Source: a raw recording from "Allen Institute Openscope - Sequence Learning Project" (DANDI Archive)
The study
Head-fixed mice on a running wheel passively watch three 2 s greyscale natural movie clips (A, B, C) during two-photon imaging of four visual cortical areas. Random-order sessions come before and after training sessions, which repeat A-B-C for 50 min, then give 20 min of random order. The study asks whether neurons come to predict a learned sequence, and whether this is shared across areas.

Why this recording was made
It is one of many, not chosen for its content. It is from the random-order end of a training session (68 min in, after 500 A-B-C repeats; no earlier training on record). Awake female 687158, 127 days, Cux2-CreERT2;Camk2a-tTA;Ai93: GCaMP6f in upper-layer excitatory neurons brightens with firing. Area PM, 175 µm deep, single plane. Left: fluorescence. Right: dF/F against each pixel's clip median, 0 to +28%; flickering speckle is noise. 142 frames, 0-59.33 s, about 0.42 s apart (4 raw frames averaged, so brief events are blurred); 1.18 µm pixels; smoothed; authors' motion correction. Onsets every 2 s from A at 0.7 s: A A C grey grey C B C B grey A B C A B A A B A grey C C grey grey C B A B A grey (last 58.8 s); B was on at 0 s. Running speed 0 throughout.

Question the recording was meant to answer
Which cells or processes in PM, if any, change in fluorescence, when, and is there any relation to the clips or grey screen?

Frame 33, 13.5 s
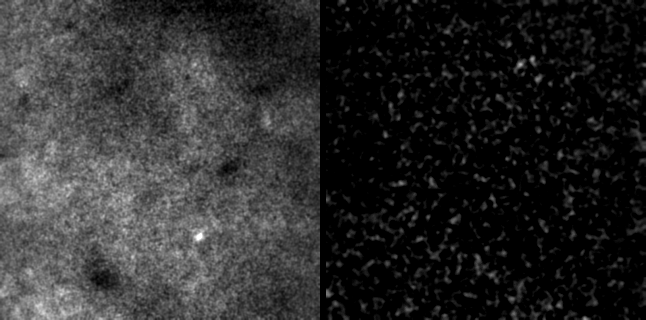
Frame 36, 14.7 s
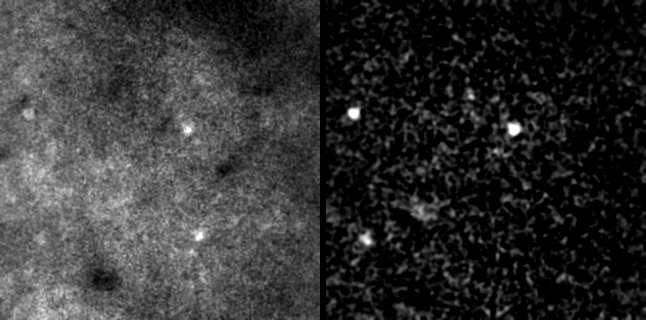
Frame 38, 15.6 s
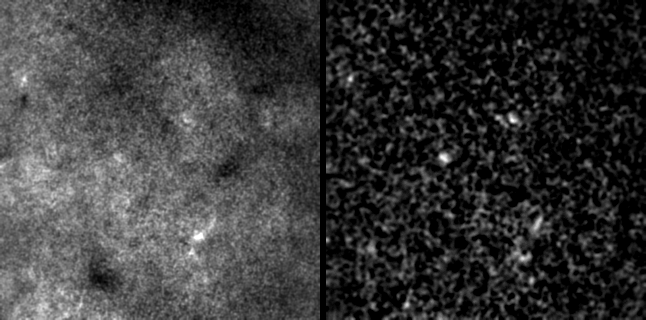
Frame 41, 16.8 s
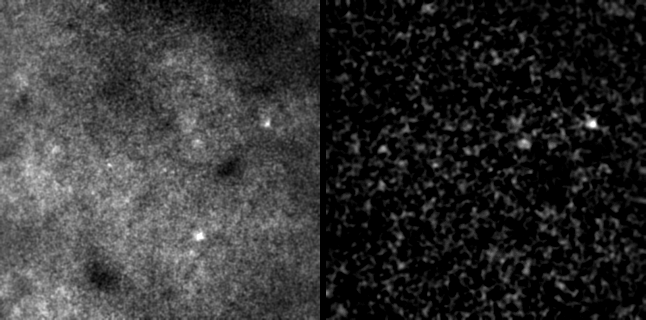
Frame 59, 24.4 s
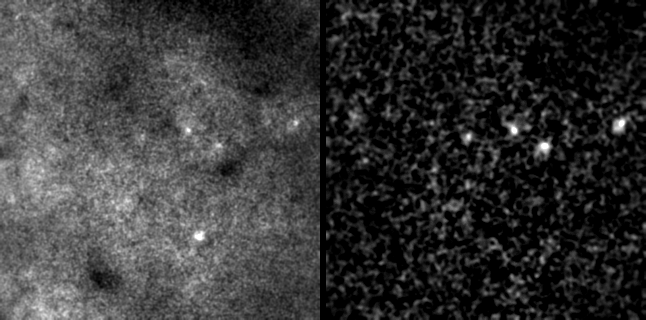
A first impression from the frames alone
The early-B site may depend on the preceding clip: active in every A-to-B transition, in only one of three C-to-B transitions. Seen: this site rises at 23.6, 29.5, 35.3, 51.3-51.8 and 55.5 s, always 0.5-1.0 s into B. It is not reported in the Bs starting at 12.7 and 16.7 s, and the 13.5 s frame is quiet there. Comparing with the onset list, the four Bs preceded by A (22.7, 28.7, 34.7, 54.7 s) all show it. Of the three Bs preceded by C (12.7, 16.7, 50.7 s) only one does, and weakly. A-to-B is the trained transition. Inference: the neuron may combine B content with learned or short-term context. The evidence is weak, because both missed Bs are also the two earliest, so slow drift in excitability, eye position or focus fits, as does adaptation by something shared between C and B. Four of four against one of three is not a significant difference. The site stays silent in grey after A (59.3 s, and no activity was noted in the grey from 38.7 s), so it does not simply fire to an expected but missing B.

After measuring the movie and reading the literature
Brief cell response skips two of seven repeats
A small spot in one mouse's visual cortex lights up about half a second into movie B on five of seven showings; both skipped showings followed movie C, but one of the five responses came after exactly the same four stimuli as one of the skips, so a learned sequence is not needed to explain it.

The decisive tests of cause could not be run: the full 20 min random block, the pre-training session and gaze or pupil are not in this excerpt. What follows concerns one site over seven showings.

The site is real. It is compact, bright over a radius of about 4-5 pixels (roughly 10 µm across); whether it is a cell body or a thick process cannot be told. On 5 of 7 complete showings of clip B it brightens by 15-28%, peaking 0.5-0.8 s after onset; outside B it never exceeds 6.4%. Both misses follow C: no signal at 12.8 s, a borderline late rise under 5% at 16.8 s. The C-to-B response at 50.8 s (15.4%) is within noise of two A-to-B responses (16.2 and 17.1%). Frame 1 may hold an eighth, insecure response.

That the cell combines B with learned context is not supported. The miss at 12.8 s and the response at 50.8 s follow the same four stimuli, C-grey-grey-C, so the last 8 s of stimulus order do not determine the outcome, though older history differs. Frame averaging does not explain the first miss, since a 22.8% response was sampled at the same phase. Two other B-locked sites respond on both Bs skipped here. Unreliability is general: 12 of 12 clip-locked sites in this movie, and 74 of 91 in six movies, give mixed outcomes after the same preceding stimulus. There is no overall advantage of the trained predecessor (55/107 against 239/455 in five post-training movies, p=0.76).

Some results point the other way. All four A-to-B responses exceed all three C-to-B ones (p=0.029, the minimum possible, post hoc). This movie's other sites lean the same way (13/22 against 26/67, p=0.18). Two distant B sites share an identical trial pattern, which suggests a common factor rather than independent chance. Both misses are also the two earliest Bs (p=0.048, against 0.14 for clip order), so drift fits, although the image is stable. A graded influence of the preceding clip, learned or by adaptation, is neither shown nor excluded.

The same field five days later, at slightly different depth, shows no clear early-B response at the matched position, with too few A-to-B trials to test.

Sparse, precisely timed, variable-gain responses to natural movies are established in mouse V1 (PMC8397750; PMC7018721). Trained-sequence studies in V1 report omission or oddball effects instead. The record does not describe this and no dataset paper was found. Best reading, inferred: an ordinary, unreliable movie-tuned response.

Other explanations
Adaptation by clip C, no learning: about 15%. For: both misses follow C. Against: 1 of 3 C>B trials gives a full response after an identical four-stimulus history. A graded effect is not excluded.
Slow drift of excitability, gaze or focus: about 10%. For: both misses are the first two of seven, p=0.048, a tighter coincidence than clip order. Against: stable image; two other B sites respond on those trials; frame 1 may hold an earlier response, insecurely.
Learned A-to-B context: about 8%. For: 4 of 4 A>B respond, A-B was trained, and the non-significant lean in the rest of this movie (13/22 against 26/67, p=0.18). Against: the 50.8 s response; no trained-predecessor advantage in five post-training movies (p=0.76); no pre-training recording of the site.
Imaging artefact, noise, averaging: about 2%. Against: z 5.2-8.4, fixed place and latency, phase-matched hit and miss.

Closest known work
Nearest: PMC8397750 (opened at passages): mouse V1 L2/3, repeated natural movie clips. Same: sparse episodes (about 0.6 s) precise in movie time with unstable gain; responses described as highly variable across repeats. Differs: V1, GCaMP6s, mainly across weeks, preceding clip not varied. What is left as new here is only the area (PM) and varied order, and one site does not establish either.
PMC7018721 (opened at passages): V1, natural images; active cells vary across trials while the image stays decodable. Differs: static images.
PMC10849505 (opened at passages): V1 L2/3, trained grating sequence; activity at an omitted element, no significant substitution error. Same question of learned order; different area, stimulus and training.
PMC12803279 (opened at passages): V1 global/local oddball; a predictable B matched the random-sequence control, repeated stimuli adapted. Differs: V1, gratings.
PMC9981605 (abstract in search only, not opened): violations enhance V1 grating responses; adaptation and prediction are both considered.

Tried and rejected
In-plane motion or lost sharpness on missed trials: rejected. Animal not seeing B then: two other B sites respond. Sampling phase of the averaged frames: rejected for 12.8 s; not tested for 16.8 s. Weak responses on missed trials: none at 12.8 s, borderline at 16.8 s. Frame 1 as an eighth response: suggestive, insecure. Trained-predecessor advantage: none overall (p=0.62 in six movies, 0.76 in five post-training, 0.69 in their 29 B-locked sites), but a same-direction lean in this movie's other sites, p=0.18. Limits of that scan: sites chosen by threshold, some false (circular-shift null 0-6 against 9-24 per movie), and some sites may belong to one neuron. Same site on day 132: field matched, site not clearly active; another early-B site there gave z 4.3, 12.6, 16.3 over three C>B trials.

